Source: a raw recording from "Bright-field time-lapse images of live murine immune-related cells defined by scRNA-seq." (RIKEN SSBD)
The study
The depositors filmed single live mouse cells, then isolated each with an automated cell picker and assigned its type by single-cell RNA sequencing. One set covers three cell lines (T cell, leukemia, hematopoietic progenitor), apparently imaged as a mixture (inferred from the file name); another covers primary blood mononuclear cells.

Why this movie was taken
It is one of many recordings in a collection pairing label-free movies with sequencing-defined cell types, and was not chosen for a particular event. The cell was assigned to the hematopoietic progenitor line. Single-plane greyscale bright field, 20x objective, 30 frames, 1 min apart, 0 to 29 min. No fluorescent marker: brightness is optical contrast and depends on focus. The field is a 32 x 32 µm crop, enlarged 4x (0.08 µm per pixel as shown), with fixed contrast and no frame averaging. The crop appears re-centred on the cell in each frame, so travel cannot be measured and surroundings may shift. Any other cell in view is of unknown type. No treatment is recorded; medium, temperature and substrate are unknown.

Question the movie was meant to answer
No specific question is recorded; what can be seen of the cell's shape, outline, internal texture and any contacts over 29 min, and do they change?

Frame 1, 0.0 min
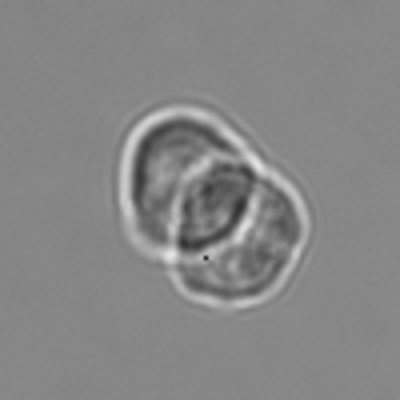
Two rounded blood-lineage bodies lie partly over each other, each apparently with an intact boundary. Both outlines continue through the shared zone and cross at two points, enclosing a darker lens where light probably passes through both bodies. This argues against a large internal compartment, but not against a single cell whose broad, flattened lobe lies over or under its main body; in this collection, recordings of single cells also show a second arc or doubled outline at times. Two stacked cells would look alike in one plane, and one plane cannot show which body is on top. If there are two, the frame does not say which is the progenitor; the partner could be a sister, another progenitor, or a T or leukemia cell from the apparent mixture.

Progenitors of this kind generally grow in suspension, with a large nucleus, little cytoplasm and an actomyosin cortex under the membrane. Cortical tension rounds them, while local actin growth or weakening can push out ruffles or blebs.

Each body is now about 11–12 µm across and smooth-edged, with no narrow protrusion or bleb, as expected of a cortex under fairly even tension. The lower body is slightly angular and its interior more mottled, but without labels I cannot assign that texture to nucleus or organelles, and the bodies may lie at different focal heights. The recording can test whether a second cell separates and whether the cortex stays quiet.

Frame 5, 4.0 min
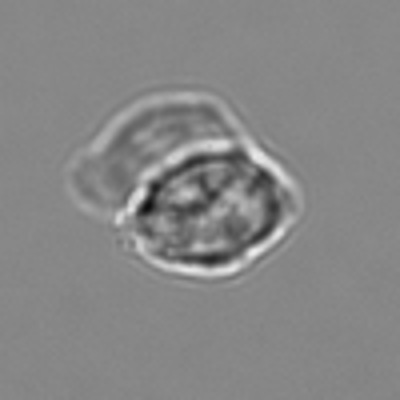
The cell material has become mechanically active: within four minutes the smooth, rounded bodies turn angular and lobed without separating. Their outlines first draw into deeper overlap by 1 min. By 2 min a broad lobe pushes out from one flank, and it lengthens over the next two minutes into a pale, curved band with a rounded end, draped around the more contrasted body. A lobe this wide, growing over minutes and not retracting, suggests actin-driven spreading or cytoplasm flowing past a softened cortex more than a brief bleb. Its low contrast probably means it is thin, though a focal shift could contribute.

The mottled oval, now about 14 by 10 µm, carries the coarse texture, while the band has little internal structure of its own. That fits one cell with a thin front, but a second cell spread beside it, or stacked with it, would look similar. Because the outlines nearly coincide at 1–2 min, I cannot trace the lobe to either starting body. Whichever reading holds, the quiet, evenly tensed cortex of the first frame did not last.

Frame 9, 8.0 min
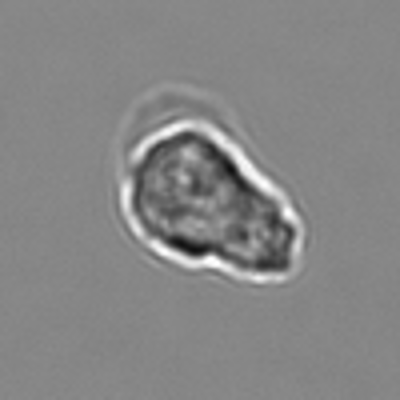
The visible body looks like one polarized cell, with a thin protrusive sheet at its broad end and a narrow, knobby rear. The rear narrows by 5 min, and at 6 min a single pear-shaped outline about 15 by 11 µm remains with no sheet and no second outline inside it. No other cell leaves or lies nearby, so the pale band was probably this cell's own front, although a neighbour lifted out of focus is not excluded. The sheet returns at 7 min, reaching about 3 µm beyond the body at 8 min. Such rapid loss and regrowth fits a ruffling lamellipodium better than a second cell.

In migrating T cells, Rac-driven actin extends the front while Rho and actomyosin control the rear uropod [PMC2808253]; that division probably operates here. From 6 to 8 min the tail swings by roughly 60°, so the cell reorients while staying polarized. Whether it travels cannot be measured in this re-centred crop.

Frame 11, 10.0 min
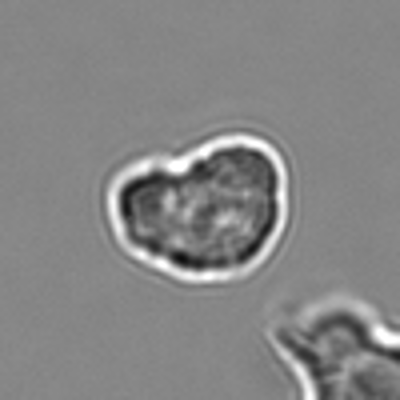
The cell has lost its clear front and rear, withdrawing its sheet and drawing in its tail to become a more compact, kidney-shaped body about 14 by 11 µm. At 9 min the sheet persists only as a faint veil while a small knob of thicker cytoplasm bulges toward it, and the rear is a blunt point; by 10 min both ends are rounded and a notch indents one side. A second loss of the sheet strengthens the reading of a ruffling lamellipodium that cycles. Branched actin assembly has probably slowed at the front while myosin-driven cortical tension pulls the cell in, perhaps before it repolarizes, but a collapse or folding of the sheet would look similar.

A neighbour of unknown type, with a pointed process and a blunt lobe, is now a few micrometres away without visible contact. Its sudden appearance could be its own travel or a shift of the crop, and a tracking switch to another cell is not excluded.

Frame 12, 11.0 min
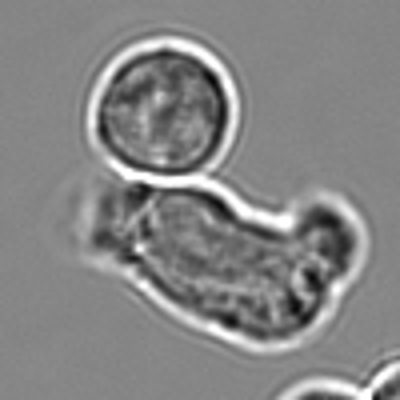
Two cells with opposite mechanics now sit side by side: a smooth round one about 11 µm across, and an elongated, polarized one about 22 µm long including its thin end. The round cell probably has even cortical tension. The elongated cell carries a faint, ribbed sheet at one end, as in an actin-driven ruffle, and a thick, rough-textured lobe at the other; which end leads is unclear. The two outlines run closely along a shared border, but the round cell barely deforms, so any adhesion has not visibly spread them against each other.

The kidney-shaped cell most likely rounded up while the process-bearing neighbour moved against it. Its footprint, about 145 µm² with the rim at 10 min, is close to the round cell's roughly 120 µm² and far below the elongated cell's roughly 250 µm², and the neighbour already showed a similar pointed, lobed margin. The alternative, that the kidney-shaped cell stretched as a round cell arrived, would need a large spread within one minute. The crop's centre now lies between the cells, so identity remains an inference.

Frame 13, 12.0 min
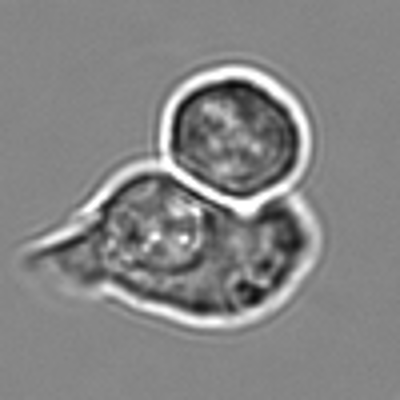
The elongated cell appears to be crawling sheet-first past the round one, which answers which end leads. Relative to the round cell, its sheet and its blunt lobe both shift roughly 9–10 µm in this minute, so the whole body has moved rather than just stretched. This speed matches fast amoeboid leukocytes in other work. The re-centred crop hides which cell truly moved, but the loss of the other neighbours from view fits the elongated cell advancing past a nearly stationary one.

The front has narrowed to a thin, pointed sheet with a sharp, folded-looking edge, probably a lamellipodium ruffling or partly lifting. The round cell now sits in the hollow ahead of the rear lobe; its outline is faceted, with a flatter side along the shared border. Pressing or weak adhesion could each do this.

A rounded region about 8 µm across, with bright granules, has become distinct in the crawling cell's front half. It may be the nucleus or a vesicle-rich zone coming into focus.

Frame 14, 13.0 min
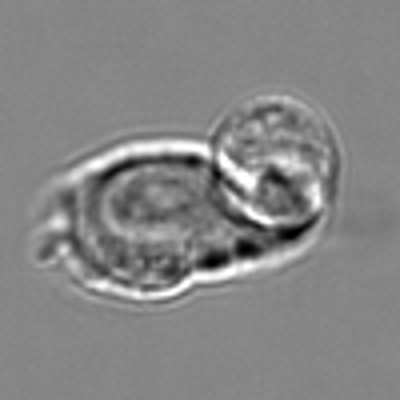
The crawling cell is still moving past the round one, but more slowly, and its body is catching up with its front. Relative to the round cell, its nucleus-like region and rear edge shift roughly 4–5 µm while the leading tip gains only about 2 µm forward. The pointed sheet has shortened to a blunt margin with small knobs, as if the lamellipodium folded or withdrew while myosin probably squeezed the rear forward. The bulky rear lobe now tapers to a wedge with dark patches, which could be vesicles or cortical folds. A faint, straight streak extends several micrometres behind the wedge; it is probably a strand of membrane drawn out as the rear detached, though it lies out of focus.

The two cells now overlap instead of lying side by side: the round outline continues across the rear, and its strong rim has thinned, so it has probably changed height, riding onto or slipping beneath the tail. It has lost its facets, so any pressing left no lasting deformation.

The bright granules are gone, but a smooth-edged oval about 8–9 µm wide remains in the front half. That favours the nucleus, with the granules probably lying at another focal height.

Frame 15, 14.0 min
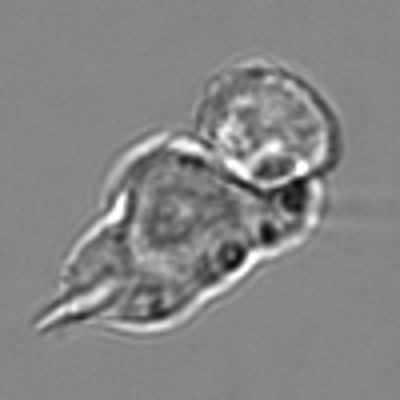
The crawling cell is now reorienting more than advancing: it re-extends its front while its body pivots beside the round cell. Relative to that cell, the leading tip swings roughly 10 µm sideways and the long axis turns by about 25°, whereas the rear barely shifts. The rear may be held by adhesion to its neighbour or the substrate, with the front steering around it; the faint streak behind the tail is now a parallel-edged strand, which fits a rear still anchored by drawn-out membrane.

The blunt, knobby margin has been replaced by a low lobe and a straight, tapering spike about 7 µm long. The spike looks too thick for a single filopodium and is more likely a folded or upright edge of lamellipodium, rebuilt by branched actin.

The dark rear patches have resolved into rounded bodies, one ring-like and about 2 µm wide, which favours vesicles or vacuoles over cortical folds. The tail itself has shortened into a rounded knob, probably through myosin contraction. The overlap with the round cell has shrunk, and that cell bulges slightly to a point where they meet.

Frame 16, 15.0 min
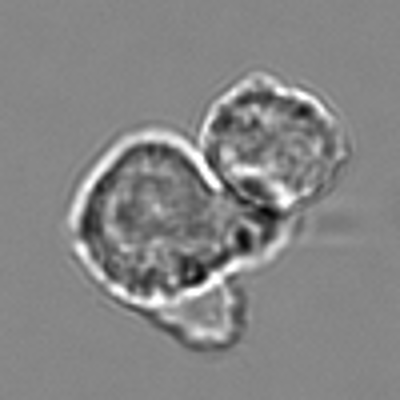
The crawling cell has given up its old front: the spike and its neighbouring lobe are gone, and that end is now a smooth, rounded dome. A thin lobe about 7 µm wide now extends some 4–5 µm from the flank, roughly 80° from the old spike. Branched actin has probably collapsed at one site and assembled at another, though the old sheet could have swept around beneath the body. The body's edge runs unbroken across the lobe's base and the lobe's rim contrast is reversed, so the lobe probably lies at another height.

The nucleus-like region has shifted about 3 µm relative to the round cell, but mostly sideways: it is only about 1 µm farther away. The body has therefore pivoted about the contact more than it has pulled from it. The tail stays against the round cell behind a narrower, waisted rear, with the faint trailing strand still behind it. Local attachment is likely, to the neighbour, the substrate or both. The ring-like body and its dark neighbour remain along the rear flank, supporting vesicles or vacuoles.

The round cell keeps its shape apart from a low peak on its far side; its changed rim suggests a height shift.

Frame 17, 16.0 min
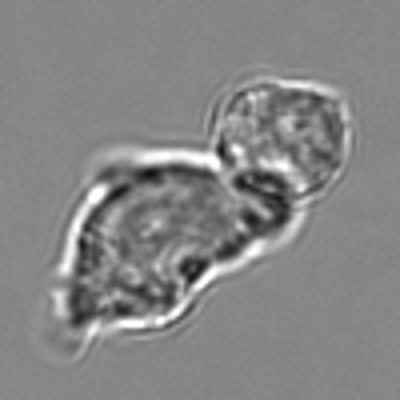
The crawling cell has repolarized again, sending its cytoplasm into a new front between the old dome and the flank lobe. That lobe is gone, and the body has stretched to about 19 µm, ending in a blunt corner with a faint veil some 2–3 µm beyond it. The veil is probably a new lamellipodium, thin or out of focus. The front has turned roughly 60–70° from the lobe and now points within about 10° of the spike of 14 min, so the flank lobe was a brief detour and the cell has recovered its earlier axis. Actin assembly may have restarted near the old front, or the lobe may have swept back.

Granular cytoplasm now fills the front ahead of the smooth nucleus-like region, which has moved only about 2 µm relative to the round cell. The protrusion has therefore outpaced the nucleus. The dark body on the flank barely shifts, supporting a persistent vesicle or vacuole.

The tail still overlaps the round cell, with dark, folded-looking structures at the contact; lasting attachment is more likely, though membrane adhesion is unproven. The round cell has lost its low peak, so that deformation was brief.

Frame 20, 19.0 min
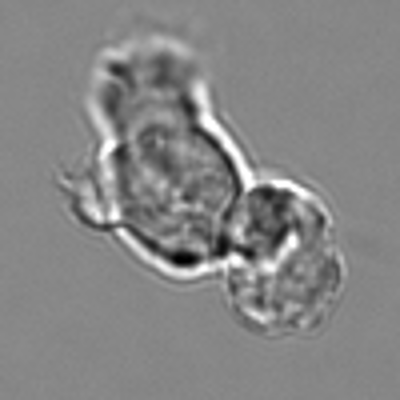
The crawling cell steers its front around in a wide arc while its tail stays at the round cell. A finely folded, ruffling margin covers its leading end at 17 min, shrinks to a blurred corner lobe by 18 min, then gives way to a broad lobe about 8 µm wide and long. The front turns roughly 130° overall, which suggests stepwise actin assembly at neighbouring sites more than collapse and reversal. The lobe's blurred tip is probably raised, and the hooked processes left on the flank may be remnants of the old margin or a second front.

The pair itself swings about 70–75°, mostly after 17 min, and re-centring cannot produce that rotation. Contact through such a swing strengthens the case for a tether, though its molecules are unknown. By 19 min a constriction sets off a dark knob over the round cell, probably a myosin-squeezed uropod, though overlapping outlines leave its ownership uncertain.

The flank body looks ring-like again at 17 min but cannot be followed confidently afterwards.

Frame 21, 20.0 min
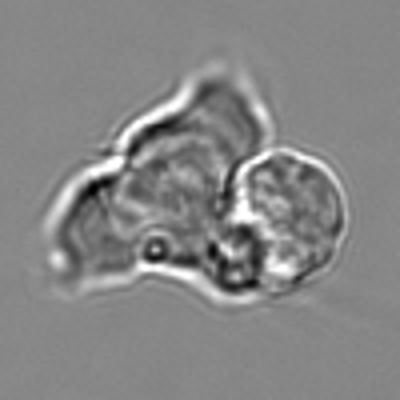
The crawling cell has split its front in two: one lobe rises beside the round cell, roughly 80° from the line to the contact, and another, about 9 µm wide, extends from the opposite side, roughly 140–150° from the first, with a notch between them. The second lobe lies where the hooked processes were, so they were probably a surviving or nascent front rather than remnants. The first is most likely the old broad lobe, shortened and swung by about 50° toward the contact, though a new one is possible. Neutrophils normally limit such secondary fronts, because protrusion raises membrane tension and inhibits actin assembly elsewhere [PMC4900667]; that brake may be weak here. The smooth nucleus-like region sits between the lobes, so neither has yet drawn it forward.

The pair has swung back by about 25°. The dark knob now slides off the round cell's top to its side and joins the crawling cell's lower margin, which favours that cell's uropod. It still touches the round cell, whose outline is smooth again, so the tether persists with less overlap. A ring-like body about 2 µm wide is again sharp on the rear flank, plausibly the earlier vesicle back in focus.

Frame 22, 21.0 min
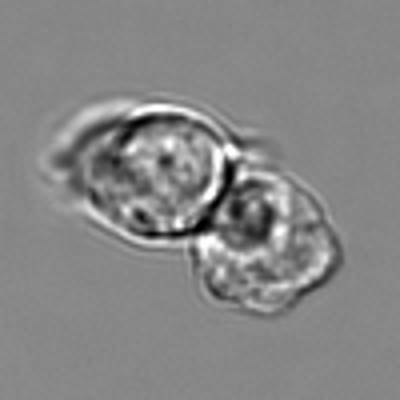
The crawling cell has abandoned its two-front state and pulled itself into a compact oval body about 12 by 11 µm, so neither lobe won outright. The lobe beside the round cell is gone, apart perhaps from a faint, short process near the contact, while the opposite one survives as a low veil reaching roughly 3 µm beyond the body. Actin assembly has probably collapsed at both fronts, more completely at one, as myosin tension gathered the cytoplasm. The smaller footprint and stronger rim suggest that the cell is now taller, though a focal shift could add to this.

The round cell has changed too. Its smooth edge is now scalloped and angular, from local ruffling or pulling at the contact, and its free edge has turned from bright to dark while most of the crawler's outer edge stays bright. A whole-field focus change would alter both, so the round cell has probably shifted height relative to the crawler.

The tether survives a turn of the pair of about 15–20°. A dark knob, 4–5 µm long, now lies over the round cell near the contact; the crawler's uropod and the round cell's own vacuole are both possible. A small dark body on the crawling cell's flank may be the earlier vesicle.

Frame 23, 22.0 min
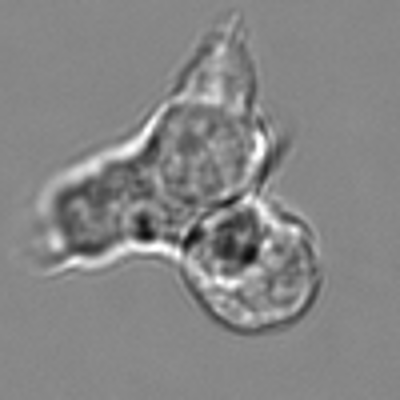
The crawling cell has burst out of its compact state and polarized in two directions at once, so the rounding at 21 min was a brief pause. The old low veil now leads a thick, granular lobe about 8 µm wide and 8–9 µm long, with a faint veil at its end and a fine spike at one corner. That front has probably survived and filled with cytoplasm. A thinner, ridged cone about 7 µm long has grown some 130° away, where the edge was smooth, suggesting a new site of actin assembly.

The cell now spans about 25 µm and its rim is weaker, as expected if it flattened. Its nucleus-like region, about 8 µm across, stays beside the contact between the two fronts. A dark body persists on the flank, supporting a lasting vesicle.

The round cell has smoothed, so its scalloping was transient, but its edge remains dark, so it probably still lies at a different height from the crawler. The dark knob keeps its place within the round outline, always on the side facing the crawler. No neck to the crawler is visible, but an overlapping uropod seen through the round cell would look the same, so its ownership stays open.

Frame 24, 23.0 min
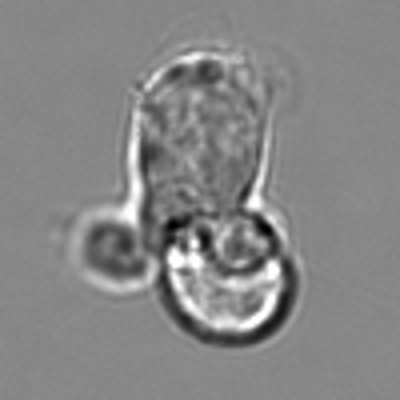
The crawling cell has resolved its two-front state in favour of the newer front. The ridged cone has broadened into a blunt dome, and the body is now a column about 11 µm wide and 13 µm long up to the contact. The older, granular lobe has probably shrunk to a round knob 6–7 µm across beside the cell's base. Its blurred, haloed look suggests that it has lifted to another height. Actin assembly has probably failed there while myosin tension drew cytoplasm toward the winner, so the front that looked better established at 22 min lost. The knob could instead be a bleb or a small neighbour.

The nucleus-like region has lost its clear edge, so its advance cannot be judged.

The tether holds, with bright and dark folds or vesicles crowding the contact. The round cell now has a broad dark edge with a bright band inside it, the reverse of the crawler's bright edge. It has therefore probably moved farther from the crawler's focal height, perhaps lifted onto its rear; the rim says nothing about stiffness. A sharply outlined body about 5 µm wide now lies within it at the contact. It may be the earlier knob, but a vacuole and an overlapping uropod both remain possible.

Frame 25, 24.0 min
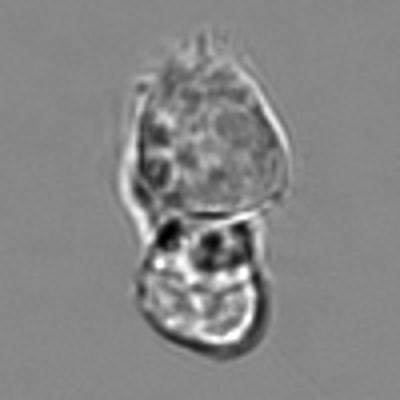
The crawling cell has consolidated into a single front and probably reeled its losing lobe back in. The knob beside its base is gone, and that flank now runs smoothly into the contact with dark and ring-like bodies along it; this favours a withdrawn lobe, though a departing neighbour cannot be excluded. The blunt dome has become a tapering front with a faint veil and fine spikes, probably a lamellipodium with actin-bundled ribs, while the body behind it has widened to about 13 µm. A smooth-edged rounded region, perhaps the nucleus, now lies against the contact, so the nucleus may trail the front.

The round cell has lost its even shape: it is skewed, its interior looks creased, and it narrows toward a sharper border with the crawler. Traction through the tether could stretch it, but its own cortical contraction could do the same. The ringed body at the contact has become a cluster of dark patches, which weakens the single-vacuole reading; several vesicles, or folded uropod membrane lying over it, are now as likely.

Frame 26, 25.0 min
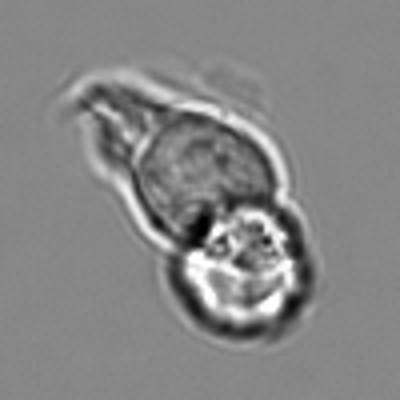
The crawling cell has swung its front aside and gathered its body behind it. The tapering, spiked margin is gone, and a folded process about 7 µm long and wide now projects some 40° from the old direction. Its two thick ridges and pale cleft suggest a gathered or upright lamellipodium. A faint veil remains on the flank near the old front, so a fresh site of actin assembly probably took over while the old sheet withdrew, though a sideways sweep is possible.

Behind the process, a smooth, rounded mass about 11 by 10 µm fills the body up to the contact. It probably contains the nucleus trailing the front, but is too large to be called the nucleus alone.

The round cell has regained a nearly circular outline while remaining attached, so its stretch was brief and recoverable, through cortical recoil or active rounding. Its broad dark edge, opposite to the crawler's bright one, fits a cell still held at another height. The dark cluster has separated into small, ring-like bodies in the part of the round outline facing the crawler. They could be vesicles, but one plane cannot say whether they lie in the round cell or in uropod membrane overlapping it.

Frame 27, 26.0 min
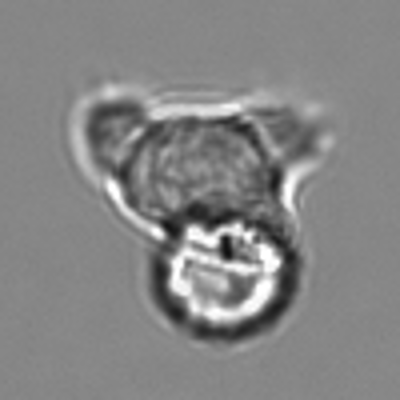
The crawling cell has split its front again, pulling back its folded process while a second lobe grows on the opposite shoulder. The old process has shortened from about 7 to 4–5 µm and lost its cleft, becoming a rounded lobe. The new one, about 5 µm long with two small knobs at its tip, lies some 130° away and just beyond the old faint veil, so it may be that front revived rather than a wholly new actin site. The margin between them has become nearly straight, probably a taut cortex stretched by competing fronts, and the rounded mass behind is broader and shorter. Neither lobe has won.

The round cell stays circular and attached, so this sideways pull does not visibly stretch it. A sharp, straight line now crosses it, and the small rings beside the contact have given way to one dark slot. The line could be the crawler's overlapping rear edge, which would place the slot in its uropod, although an internal fold of the round cell remains possible.

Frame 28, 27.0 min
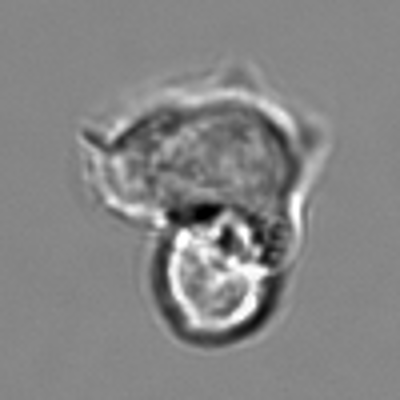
The crawling cell has ended its two-lobed split without a clear winner, spreading its protrusive edge into a broad arc. The taut margin between the lobes now bulges outward behind a faint veil with two small peaks, the larger reaching about 2–3 µm beyond the body, and the knobbed lobe has thinned into this veil as the thick body moved into its base. The older lobe has swung toward the round cell and merged with the body, which is now about 15 µm wide; granular cytoplasm fills it up to a ribbed edge with a short spike. Actin assembly has probably spread along the cortex as tension between the fronts relaxed.

The crawler's rear flank now wraps farther around the round cell, enclosing a patch of small dark bodies, probably vesicles or folded tail membrane. The straight line has broken into an angular pocket around the dark slot, which fits a mobile, overlapping uropod better than a fixed fold. The round cell stays attached but has become slightly oval, perhaps under traction.

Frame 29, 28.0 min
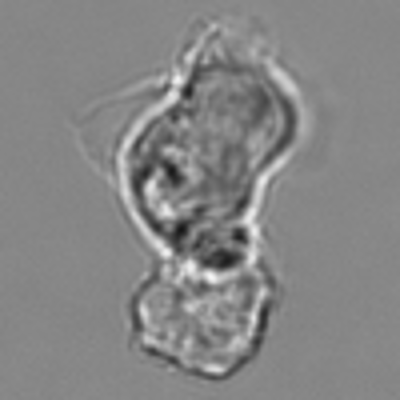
The crawling cell has turned its broad front into a single axis leading away from the round cell, stretching to about 17 µm and narrowing toward the contact. Its far end now carries ridged, folded membrane reaching 3–4 µm beyond the body, probably an actin-driven ruffle, while the veil on one shoulder has faded. On the opposite flank, the body has drawn back from a thin triangular sheet whose point lies near the former spike; this is probably the old front, still adherent as its cytoplasm withdrew.

The tail has largely slid off the round cell into a rounded end about 5 µm wide that abuts it. The dark bodies now lie within this tail, so those seen at the contact since 19 min more likely belonged to the overlapping uropod than to the round cell. Lysosomes gather at the rear of migrating dendritic cells [PMC8184920], so vesicles there would be expected, though nothing here identifies them.

The tether holds, but the round cell has become angular and mottled. Its dark edge has thinned, so as the tail slid off it has probably come back toward the focal plane; traction or ruffling could explain its angular shape.

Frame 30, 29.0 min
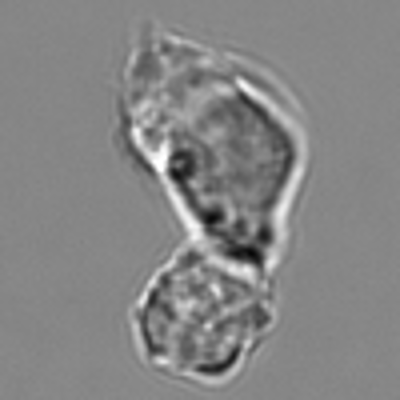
The crawling cell has turned its ridged front into a broad, granular lobe, about 9 µm wide, that leans toward the side of the former triangular sheet. That sheet's point is gone, so its adhesion was short-lived; it either withdrew or was gathered into the lobe. A faint veil has returned along the opposite shoulder, so actin assembly probably still spans a wide arc rather than a fixed site.

The flank below the lobe has drawn in by about 4 µm and straightened, while the opposite waist has filled out by roughly 3 µm. Myosin-driven contraction could have shifted cytoplasm across the cell, though pivoting about the tail would look similar.

The dark slot has moved 1–2 µm with the tail, supporting its place in the uropod, and a 2 µm ring-like body on the drawn-in flank fits a vesicle.

The round cell remains attached and is rounder overall, with a small knob near the contact, from ruffling or pulling; its edge is bright again, so it has probably returned to the crawler's height. The tether lasts to the end. Which cell is the assigned progenitor is not shown, but three other progenitor-assigned cells in this collection stay nearly round, whereas one leukemia-assigned cell has the crawler's elongated shape, ruffled front and dark rear bodies. The round cell is therefore the likelier progenitor, on few examples.

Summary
A motile blood-lineage cell repeatedly rebuilds its front while its rear stays in contact with a rounder neighbour. In migrating T cells, Rac-driven actin extends the front and Rho and actomyosin control the uropod [PMC2808253]; that division probably operates here, though no molecule was labelled. At 0 min two smooth, rounded outlines overlap, but no second cell is seen to leave and by 6 min there is one outline, so a single cell with a broad lobe is as likely as a stacked pair. From 2 to 9 min lobes and thin sheets come and go; by 10 min the cell is compact. By its size it is probably the round cell of 11 min, met by a larger, elongated neighbour. The elongated cell moves past the round one, sheet first, shifting 9–10 µm relative to it by 12 min, and a faint strand trails from its rear at 13–15 min. From about 14 min its rear stays at the contact while its front steers around, swinging the pair about 80° by 19 min. The front splits at 20, 22 and 26 min, collapses at 21 min, and consolidates at 23–24 and 28 min. From 21 to 28 min the round cell's edge contrast is reversed while the crawler's is not, so it probably sits at a different height, perhaps lifted on the crawler's rear. At 29 min the motile cell is still elongated and attached. The round cell deforms only modestly and for short periods.

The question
The movie answers this partly. Shape and outline clearly change: smooth and rounded at 0 min, then, in the crawling cell, drawn out with a pointed sheet at 12 min, broad-lobed at 19 min, tapered with fine spikes at 24 min and waisted at 29 min. Contact is visible at 12, 19, 24 and 29 min, and is continuous from 11 min in the one-minute series, though adhesion is not proven. Internal texture also changes: granules, ring-like bodies and a smooth nucleus-like region appear and fade, but height and focus shifts could cause much of this. The movie does not show which cell is the sequenced progenitor. Size continuity across 10–11 min and comparison with other recordings favour the round one: three other progenitor-assigned cells stay nearly round, while one leukemia-assigned cell crawls with a ruffled front, dark rear bodies and faint trailing streaks like the motile cell here. The sample is small, and the tracked cell of 2–9 min is more polarized than those progenitors.

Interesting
1. The motile cell's rear keeps touching its neighbour through large swings (14–29 min). This suggests a tether, perhaps uropod adhesion, since T-cell uropods are rich in adhesion receptors [PMC3619129]. I am fairly sure the contact persists, but unsure it bears load. Gentle flow or micropipette separation, with integrin or selectin blocking, would test it.

2. Fronts compete within minutes, and the established one can lose: the granular lobe of 22 min had shrunk to a knob, probably a withdrawn lobe, by 23 min while the newer cone broadened. In neutrophils, membrane tension raised by protrusion inhibits actin assembly elsewhere [PMC4900667]; that or a limited actin supply could couple the fronts. I am moderately sure of the switching, but unsure of its cause. Rac and actin reporters filmed at intervals of a few seconds, with Arp2/3 or myosin inhibition, would test it.

3. Dark and ring-like bodies gather near the contact (24, 29 min). They could be vesicles in the uropod, where lysosomes collect in migrating dendritic cells [PMC8184920], or folded membrane. By 28–29 min they appear to lie in the motile cell, but their nature is unknown. Membrane and lysosome dyes with z-stacks would separate these and test the height shift, and different dyes in the two cells would settle ownership.

